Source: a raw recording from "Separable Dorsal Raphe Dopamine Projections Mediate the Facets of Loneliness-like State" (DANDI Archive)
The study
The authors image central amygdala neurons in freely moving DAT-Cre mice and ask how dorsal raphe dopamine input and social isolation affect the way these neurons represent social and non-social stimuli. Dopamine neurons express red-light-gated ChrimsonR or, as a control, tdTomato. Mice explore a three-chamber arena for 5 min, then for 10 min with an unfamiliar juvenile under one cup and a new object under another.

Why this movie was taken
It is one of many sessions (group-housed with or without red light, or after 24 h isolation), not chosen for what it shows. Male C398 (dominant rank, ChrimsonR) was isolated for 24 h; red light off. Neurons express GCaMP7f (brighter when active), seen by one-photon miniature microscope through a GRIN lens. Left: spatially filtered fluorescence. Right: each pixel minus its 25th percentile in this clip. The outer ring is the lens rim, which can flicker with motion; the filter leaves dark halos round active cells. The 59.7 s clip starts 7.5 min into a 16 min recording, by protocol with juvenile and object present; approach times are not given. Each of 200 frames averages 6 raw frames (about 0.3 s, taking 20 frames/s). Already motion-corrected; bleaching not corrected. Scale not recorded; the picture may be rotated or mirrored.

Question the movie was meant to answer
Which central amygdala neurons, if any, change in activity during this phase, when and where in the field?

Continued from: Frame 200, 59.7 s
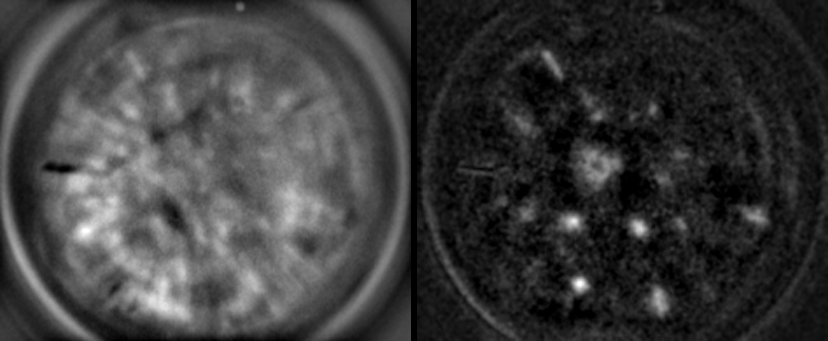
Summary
The central amygdala is a mostly GABAergic network in which excitatory input, neuromodulation and mutual inhibition shape which neurons fire. Spiking admits calcium and brightens GCaMP7f, which fades as calcium is cleared. In this isolated mouse, with red light off, sparse sets of neurons took turns, and several neurons re-entered later sets.

Early cells faded within a few seconds, and a larger mixed group was active by 7.2 s. It dissolved by 11.7 s, leaving nearly one strong neuron at 12.9 s. A central group followed at 15–18 s, then a lower-edge neuron from about 18 s to at least 31.2 s, with a broad lower-edge patch. A neuron beside the dark streak was strong from 31.2 s, peaked at 34.8 s and fell to half by about 45–47 s. From 49.5 s recruitment broadened, and several compact cells plus a broad central source were active at 59.7 s.

Some cells rose within about 0.6 s and lost half their signal in roughly 2–4 s, suggesting bursts; others rose over seconds and took 8–10 s or more to halve, probably through continued spiking. Most tissue stayed near its low level.

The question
The movie answers this partly. Scattered neurons clearly change activity: upper cells at 0.0 s, a lower far-side cell peaking at 11.7–12.9 s and again near 53 s, an upper cell at 16.8, 31.8 and 56.4 s, far-side and streak-side cells at 31.2 s, the streak-side cell and an upper patch at 39.6 s, and central and lower cells at 59.7 s. No single region holds all the activity.

The soma-sized signals are the firmest evidence; elongated or diffuse ones are less certain, and streaks that brighten with the rim are probably movement. Subtracting the 25th percentile can hide tonic firing and decreases. Similar sparse turnover occurs in one clip from an isolated no-opsin mouse and one from a group-housed mouse, so turnover by itself is not a sign of isolation or of ChrimsonR. Without approach times or other phases, the movie cannot show social or object responses, or effects of isolation or dopamine.

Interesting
1. Cells are reused in changing company. The same compact footprints brighten repeatedly: a far-side cell at 5.7, 34.5 and 54 s, an upper cell at 16.8, 31.8 and 56.4 s, a lower far-side cell at 12 and 53 s, and the lower-edge cell at 24, 40 and 59 s. Across about 50 candidate sources, 23 brightened at least twice. Confidence is high for these compact cells, although neighbours can overlap; extract demixed traces and test whether partners repeat above chance.

2. Firing may last very differently between cells. The streak-side neuron kept about half its peak signal more than 10 s after peaking, while abruptly firing cells lost half in 2–4 s. This could reflect sustained input, intrinsic excitability, calcium handling or cell type. The difference is clear, its cause unknown. Deconvolve full-rate traces, then record identified types, such as somatostatin or PKCδ neurons, in slices.

3. Close neighbours sometimes fire in succession, as at 9.6–11.7 s and 40.2–47.1 s, but over the whole clip neighbours did not follow one another within 0.9–3 s more than time-shuffled traces would. Their correlation was slightly negative, as it was in the no-opsin clip, and filter halos alone can cause that. Local inhibition is therefore not shown. Repeat the test on unfiltered, demixed traces, then probe connections by two-photon stimulation with paired recording.

